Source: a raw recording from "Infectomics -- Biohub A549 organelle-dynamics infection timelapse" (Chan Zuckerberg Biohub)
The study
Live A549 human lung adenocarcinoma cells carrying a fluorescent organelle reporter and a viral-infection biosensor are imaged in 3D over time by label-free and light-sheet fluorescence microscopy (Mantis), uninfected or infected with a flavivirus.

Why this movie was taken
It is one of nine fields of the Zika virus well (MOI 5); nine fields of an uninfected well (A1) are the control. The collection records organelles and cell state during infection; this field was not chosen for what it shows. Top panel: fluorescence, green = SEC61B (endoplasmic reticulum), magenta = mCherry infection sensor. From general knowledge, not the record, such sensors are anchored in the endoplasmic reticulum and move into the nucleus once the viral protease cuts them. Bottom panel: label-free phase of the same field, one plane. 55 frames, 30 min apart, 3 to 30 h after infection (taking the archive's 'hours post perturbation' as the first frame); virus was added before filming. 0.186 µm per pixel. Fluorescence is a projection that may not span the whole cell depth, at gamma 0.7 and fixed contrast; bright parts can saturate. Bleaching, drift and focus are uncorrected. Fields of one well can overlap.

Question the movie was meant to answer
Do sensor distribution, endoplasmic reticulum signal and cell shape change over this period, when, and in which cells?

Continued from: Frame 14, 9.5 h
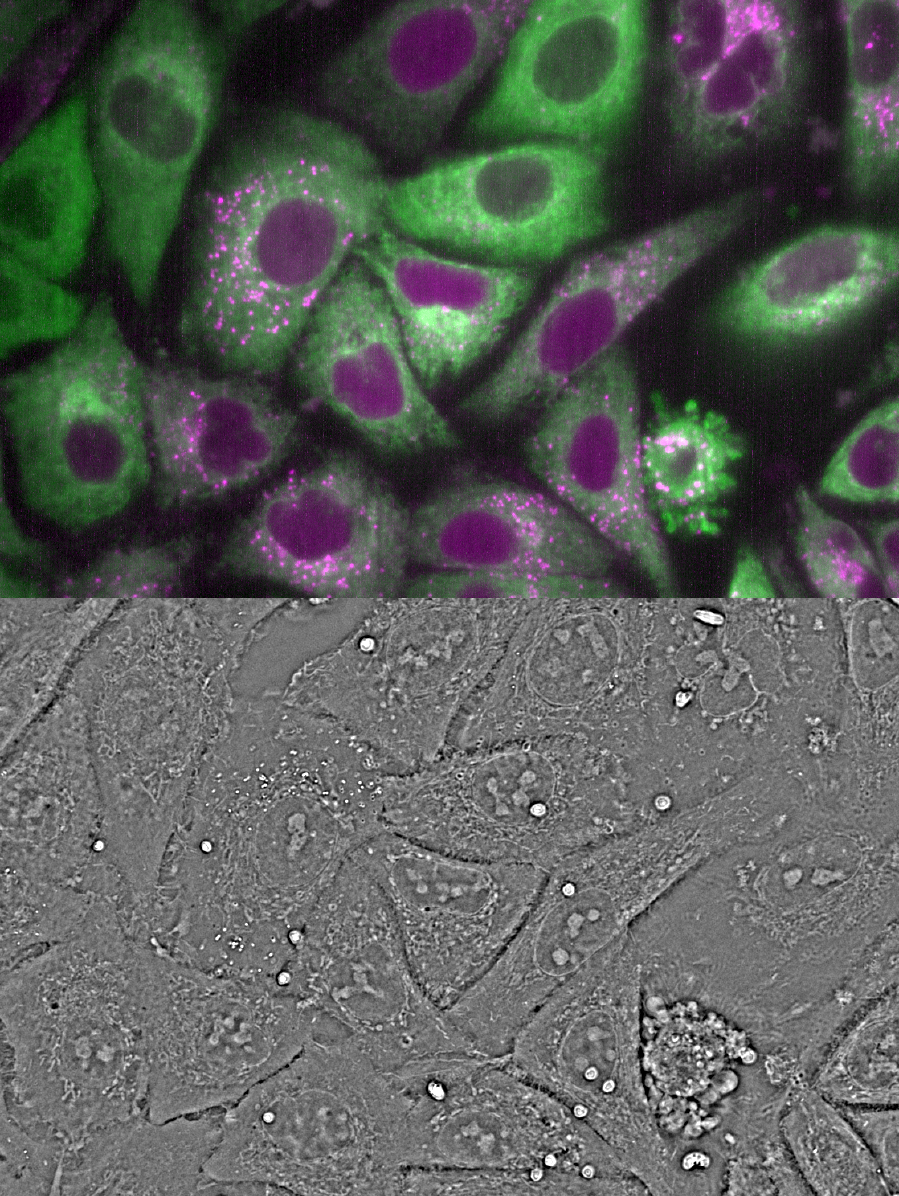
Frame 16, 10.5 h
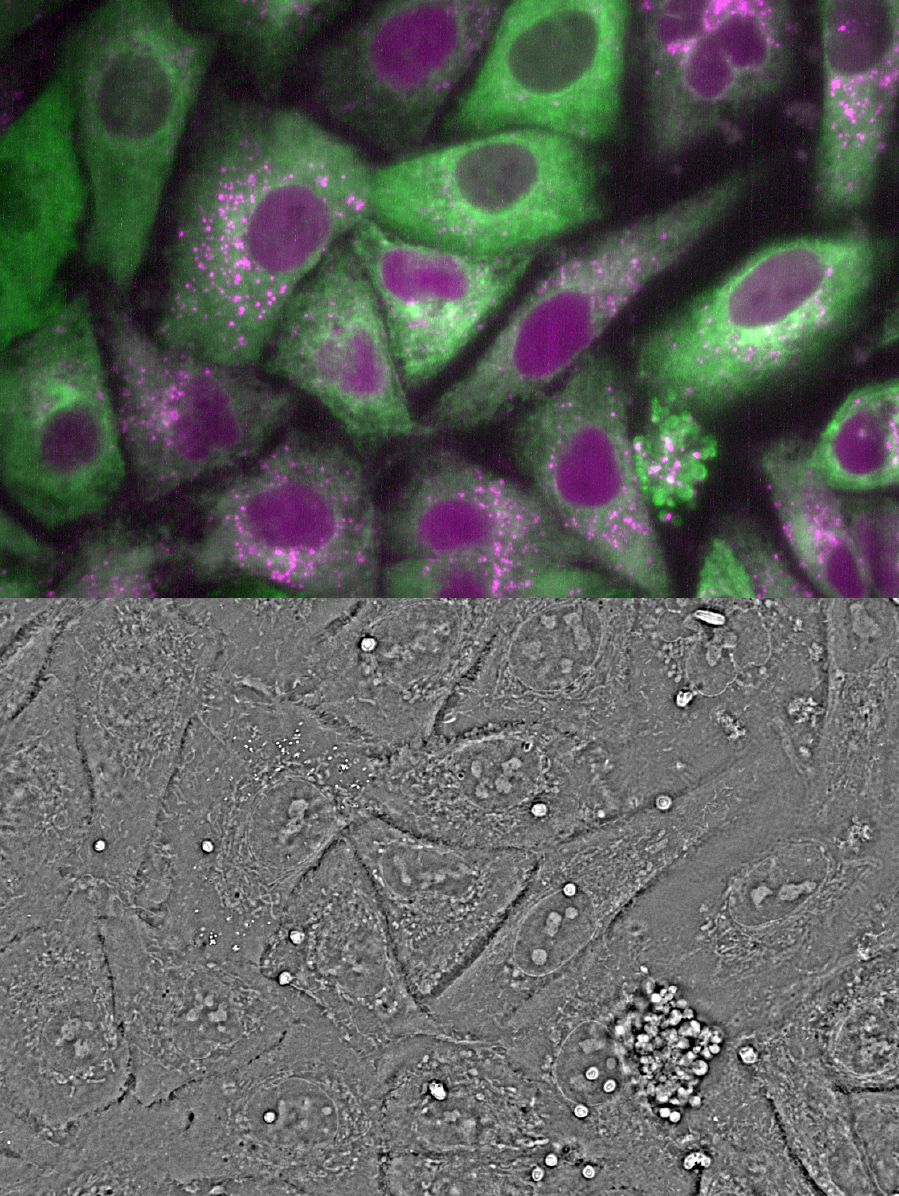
The dying cell now breaks up instead of recovering. The ER-poor hollow at its centre, probably the remnant of its nucleus, is no longer visible by 10.0 h. By 10.5 h, the shrunken body has become a cluster of small, highly refractile beads. SEC61B and bright mCherry puncta are still held within them, so ER and puncta are being parcelled into fragments. This strengthens the case for apoptosis, in which caspase-driven actomyosin contraction packages a cell into bodies, but secondary lysis or another blebbing death remains possible, and the trigger is unknown.

The diamond-shaped cell, now an elongated oval, extends its SEC61B-filled cytoplasm into the open space toward the corpse, until the two nearly touch. It may be spreading into the vacated area, but no engulfment is visible.

Nuclear mCherry keeps rising: in the diagonal cell and the polygonal neighbour it gains roughly a third within this hour and now exceeds the cytoplasm, and the oval cell's nucleus begins to brighten. In the first daughters, ER again overlies the nuclei, making their dimmer nuclear signal ambiguous. Because nuclear mCherry gains faster than the cytoplasm, uniform brightening or focus is a weaker explanation and sensor cleavage a stronger one.

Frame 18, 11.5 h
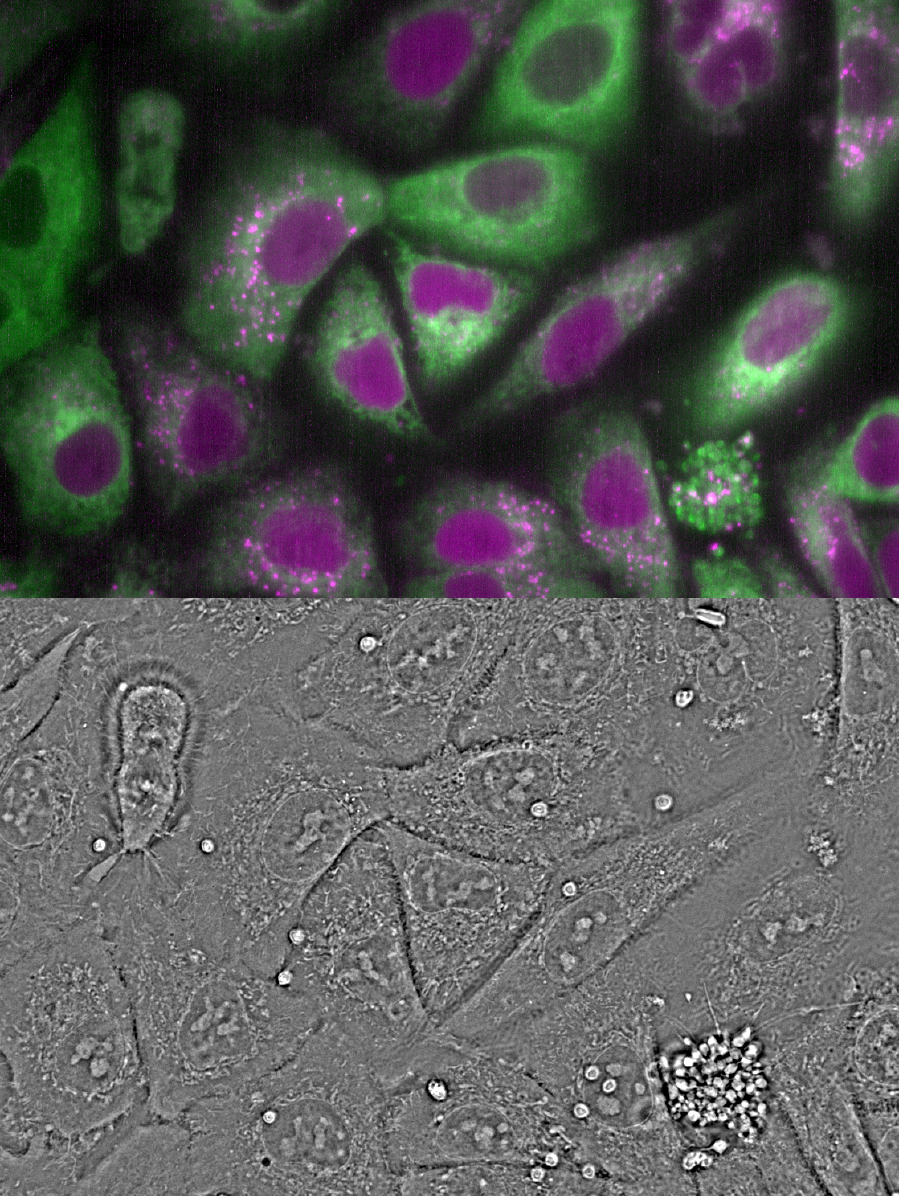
A further cell now retracts and rounds, probably entering mitosis. The tall, flat cell at upper left still has a smooth oval nucleus at 10.5 h. By 11.0 h its margins pull in, leaving a narrow tail, and the nucleus gives way to irregular SEC61B-poor patches. By 11.5 h it is a thick, slightly waisted body fringed with retraction fibres. Envelope breakdown and chromosome movement would fit, but no clear plate or separated daughters are visible, so stress contraction remains possible.

The corpse persists as a rounder cluster of finer beads retaining SEC61B and puncta. The oval cell no longer reaches it, weakening the idea that it was moving in to fill the space or engulf it.

Nuclear mCherry climbs further in most cells, including the first daughters, the oval cell, the polygonal cell and the ER-bright cell above the diagonal cell, whose nucleus now matches its cytoplasm; the diagonal cell holds steady. Peripheral ER and puncta blur together, so a focal shift contributes to sharper nuclei, but uninfected nuclei filmed at the same time do not brighten. Sensor cleavage is the best explanation.

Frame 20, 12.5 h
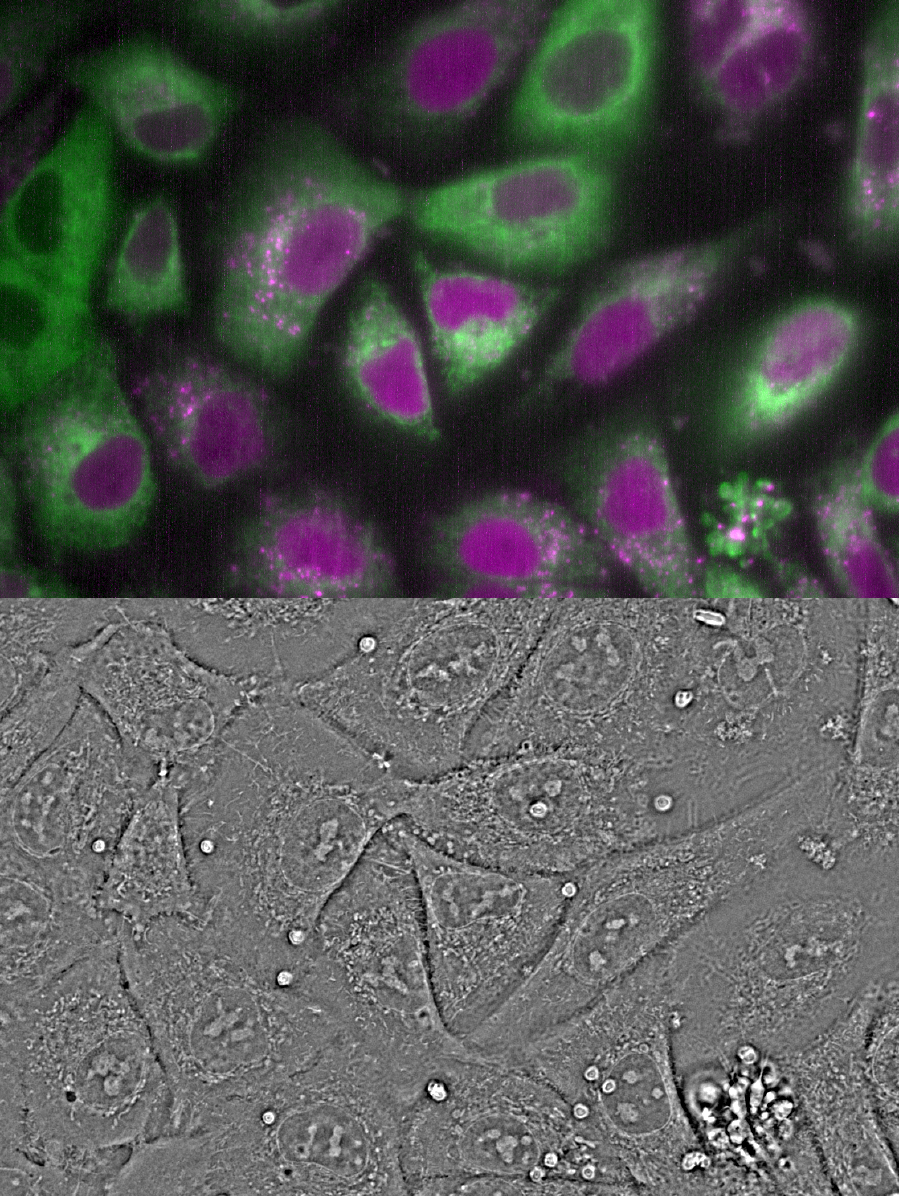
The waisted cell completes division, which settles my 11.5 h doubt: its waist was probably a cleavage furrow rather than a stress contraction. By 12.0 h two angular daughters meet at a narrow junction with a small refractile dot, probably the midbody of the intercellular bridge. That link persists at 12.5 h, so final abscission may still be pending. SEC61B already outlines an ER-poor nucleus in each daughter, and mCherry becomes faintly visible inside, consistent with import after the envelope reseals. The upper daughter spreads faster and wider, while the lower stays narrow.

The corpse is coarsening: its fine beads give way to fewer, larger, ring-like SEC61B vesicles in a looser cluster, still holding bright puncta. Swelling or fusion of fragments during secondary lysis is likely, with no engulfment visible.

Nuclear mCherry now stands above the cytoplasm in nearly every reporter-bearing interphase cell, about 1.2-1.9 times it, including the ER-bright cell above the diagonal cell that lagged at 9.5 h. Over the same hours uninfected nuclei stay dimmer than their cytoplasm. Widespread sensor cleavage by the viral protease therefore fits best, with cells differing in onset and reporter level.

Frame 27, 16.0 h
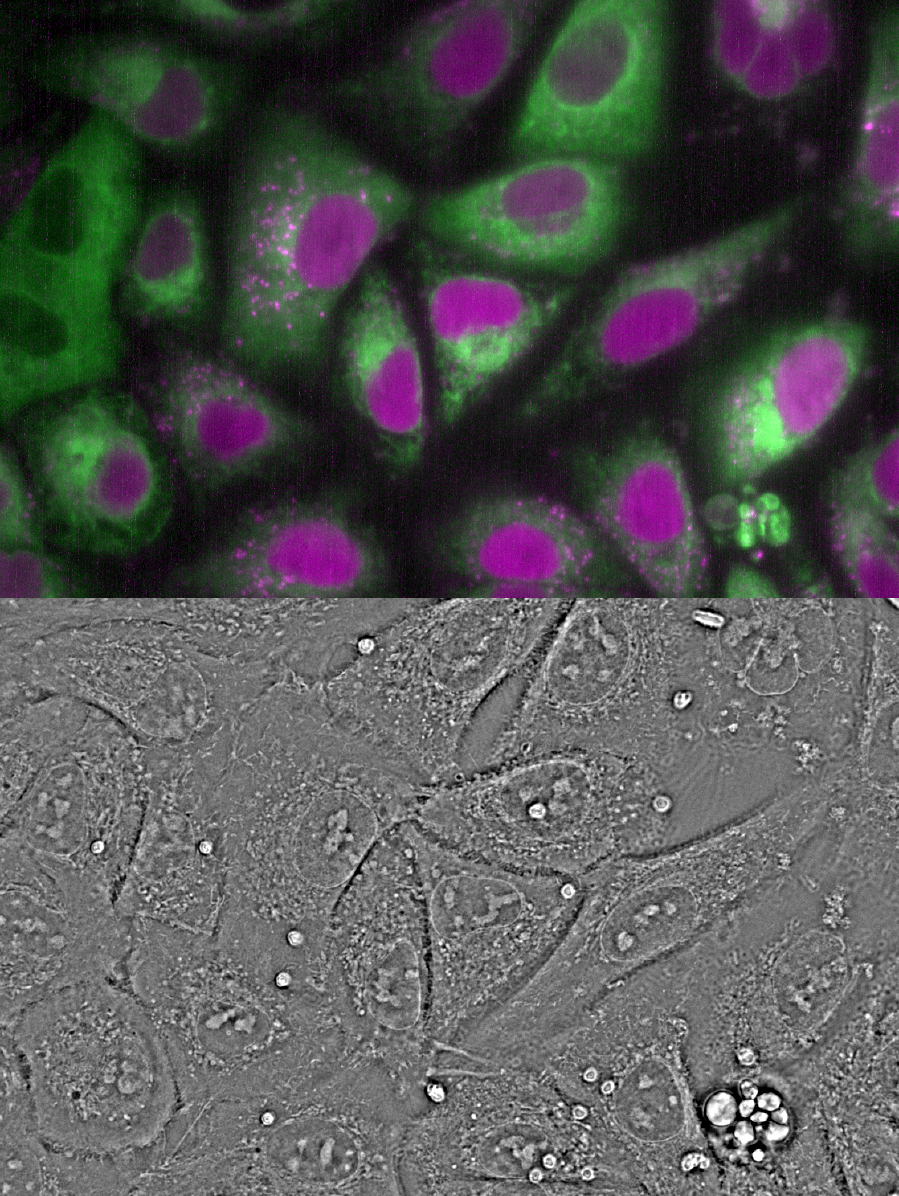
Several cells now gather ER beside the nucleus, the first ER change here that fits viral remodelling. It is clearest in the oval cell: between 12.5 and 16.0 h its SEC61B condenses stepwise into a dense mass against one side of the nucleus, and nuclear mCherry rises. In other work, flaviviruses concentrate ER into perinuclear replication compartments (PMC10754076), and Zika packs central ER into dense tubular matrices (PMC7708840). Nuclear mCherry also rises in the ER-bright cell nearby, though to a lower level, so different reporter stores rather than absence of cleavage may explain dimmer nuclei. Uninfected cells also bank ER on one side of the nucleus but form no mass this compact at this hour, although such masses are rare in another Zika field too. Cell thickening or stress could still contribute.

The first daughters also hold dense ER beside their nuclei, and the lower-left cell heaps ER next to its nucleus, leaving a lacy periphery. The large punctate cell's nuclear mCherry rises too.

The latest daughters flatten apart by 13.5 h and their bridge is no longer visible, so abscission has probably finished. The corpse coarsens into fewer, swollen vesicles, one SEC61B-poor by 15.0 h, consistent with secondary lysis.

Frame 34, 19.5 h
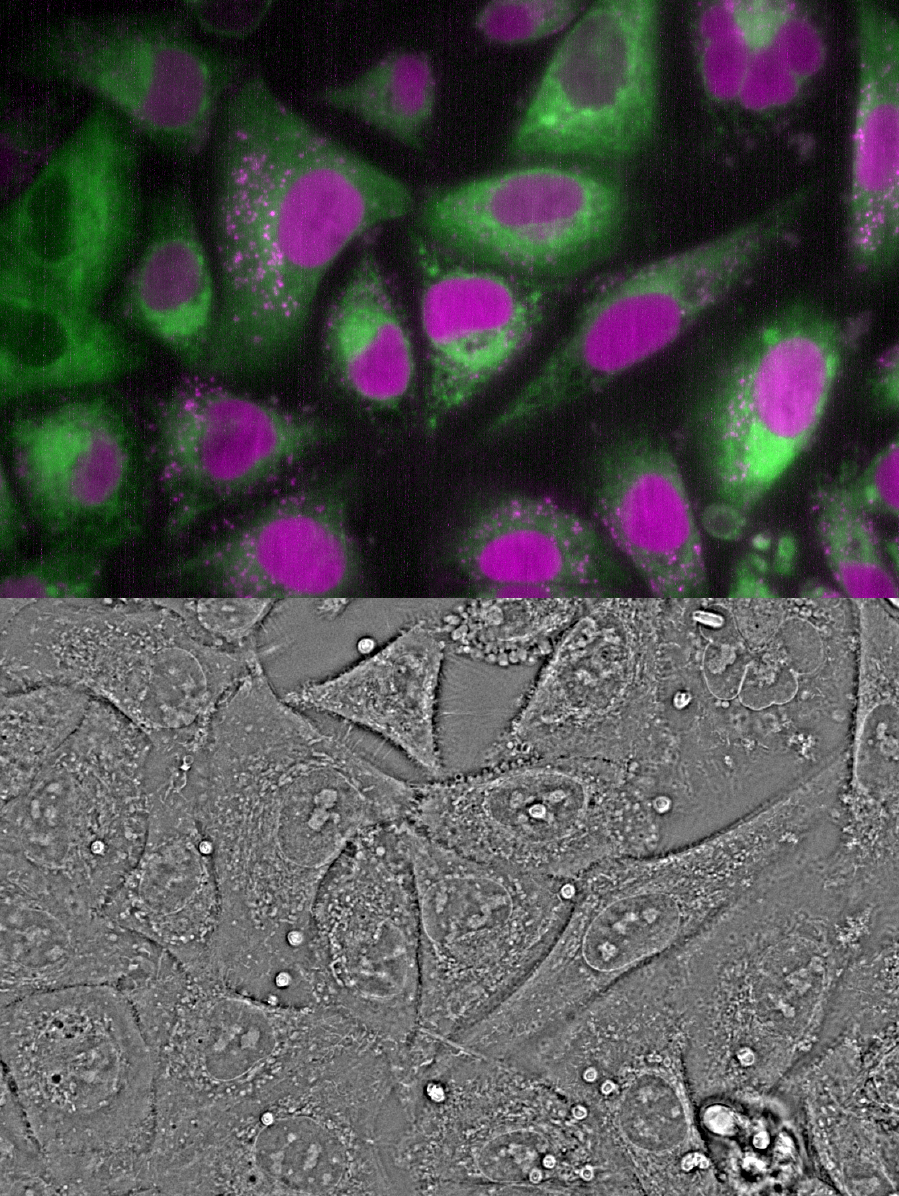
A cell at the top of the field divides, and its mCherry shows how the nuclear signal behaves. Its bright nuclear mCherry disperses into the cytoplasm by 16.5 h, leaving a dark centre where condensed chromosomes probably exclude it. The cell has rounded on retraction fibres by 17.0 h, and two compact daughters are present by 18.0 h. By 18.5 h each has refilled its nucleus with mCherry while spreading. Loss at envelope breakdown and rapid re-import indicate a soluble, nuclear-targeted pool, as cleaved sensor would be. Uninfected nuclei, including those of cells that divide, remain dimmer than their cytoplasm, so cleavage by viral protease is strongly supported; a cell with active protease can evidently still divide.

Juxtanuclear ER persists in the oval cell, the first daughters and the lower-left cell, whose nucleus is pressed into a narrower, indented shape. This persistence makes focus a weaker explanation and viral remodelling more plausible, but Golgi-centred crowding could look similar. Two ER-bright cells at the left edge keep dark nuclei but show little sensor anywhere, so they are poor negative controls.

The corpse loses much of its SEC61B signal as its vesicles disperse, consistent with continuing lysis.

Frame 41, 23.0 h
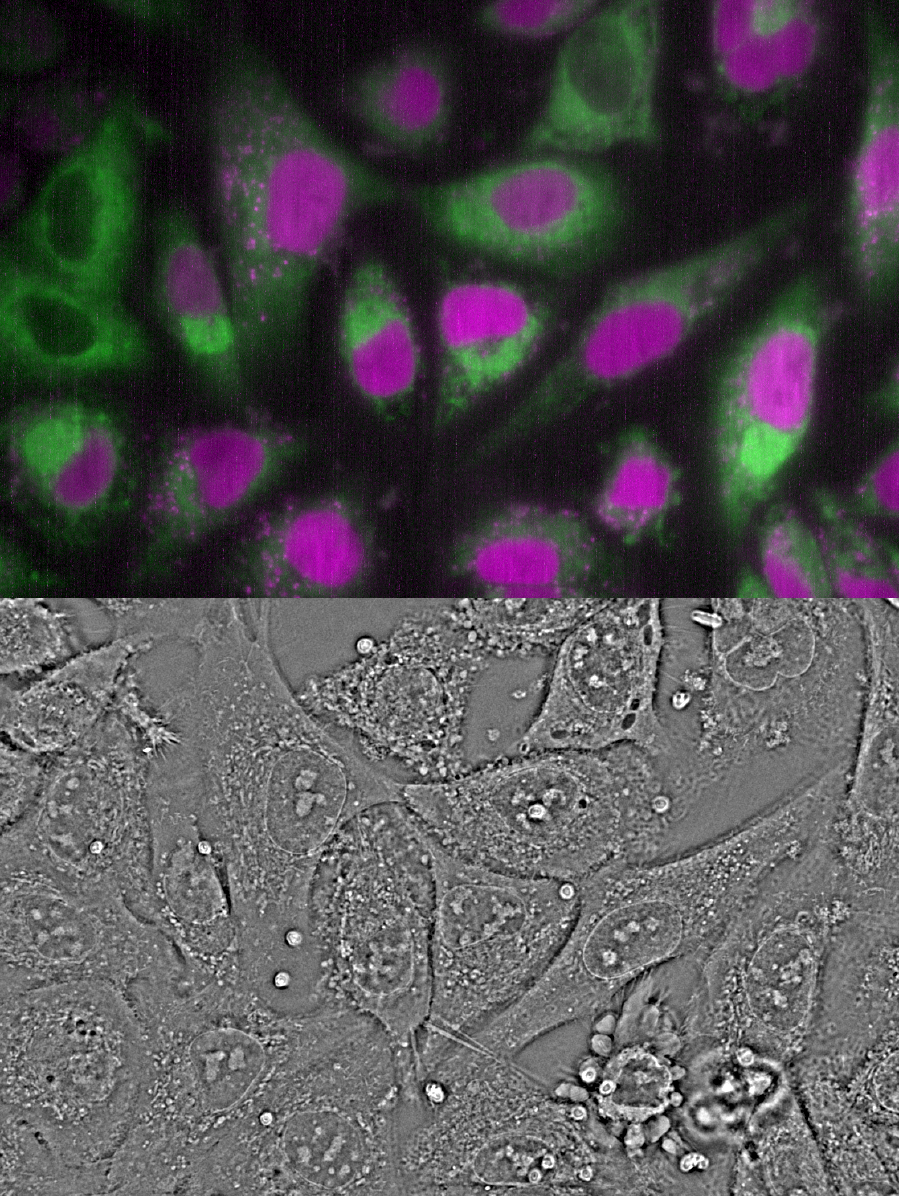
A second cell dies, and unlike the first it had strong nuclear mCherry beforehand. The cell beside the old corpse is still spread at 22.5 h, although shorter than at 19.5 h. By 23.0 h it has collapsed into a small body ringed by large blebs. Its nucleus has shrunk but still concentrates mCherry, so its contents have not obviously leaked out. This fits early apoptosis with chromatin condensation. Infection-driven death is plausible, but most cells with bright nuclei survive, and the first death lacked that rise.

Juxtanuclear ER becomes more compact in the survivors. The small cell left of the large punctate cell gathers SEC61B into a dense cap below its nucleus, and the lower-left cell's mass presses on an increasingly narrow nucleus. Their persistence over hours supports viral remodelling without proving it.

The ER-bright cell at the top instead loses SEC61B and nuclear mCherry signal, while phase-dark vacuole-like bodies appear at its margin from 22.0 h, perhaps swollen endosomes or ER. The old corpse's SEC61B vesicles are largely gone, although its refractile remnant remains.

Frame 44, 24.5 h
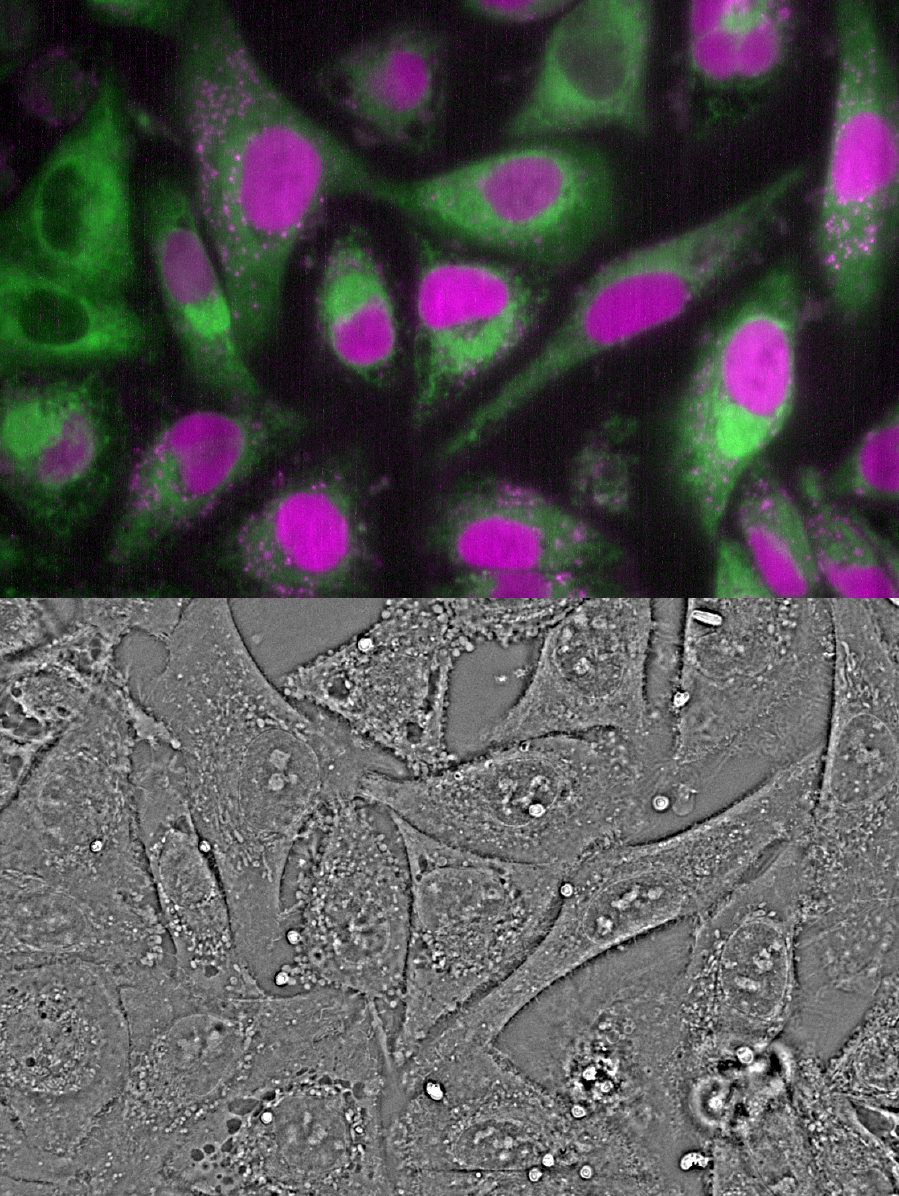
The second dying cell now loses its soluble contents, so its nuclear and plasma membranes have probably failed. At 23.5 h its shrunken body has stretched into a spindle and its distorted nucleus still holds mCherry. By 24.0 h that signal is gone, leaving a SEC61B-lined hollow with some puncta, and phase shows only a small cluster of beads. Loss of nuclear mCherry within one frame, while membrane-bound SEC61B partly remains, suggests rapid lysis after apoptosis-like blebbing and supports a soluble nuclear mCherry pool.

Vacuoles appear elsewhere. The bright-nucleus cell at the bottom has a phase-dark cluster along its margin by 24.5 h, and the granular cell at the top has larger dark bodies while its nucleus looks smaller. Zika can cause ER-derived vacuolation in other cells, but endosomes or macropinosomes remain possible. The marginal bodies in the neighbouring ER-bright top cell are no longer evident, so vacuoles need not mean imminent death.

Juxtanuclear ER persists in the oval cell and first daughters; the two dark-nucleus cells remain unchanged.

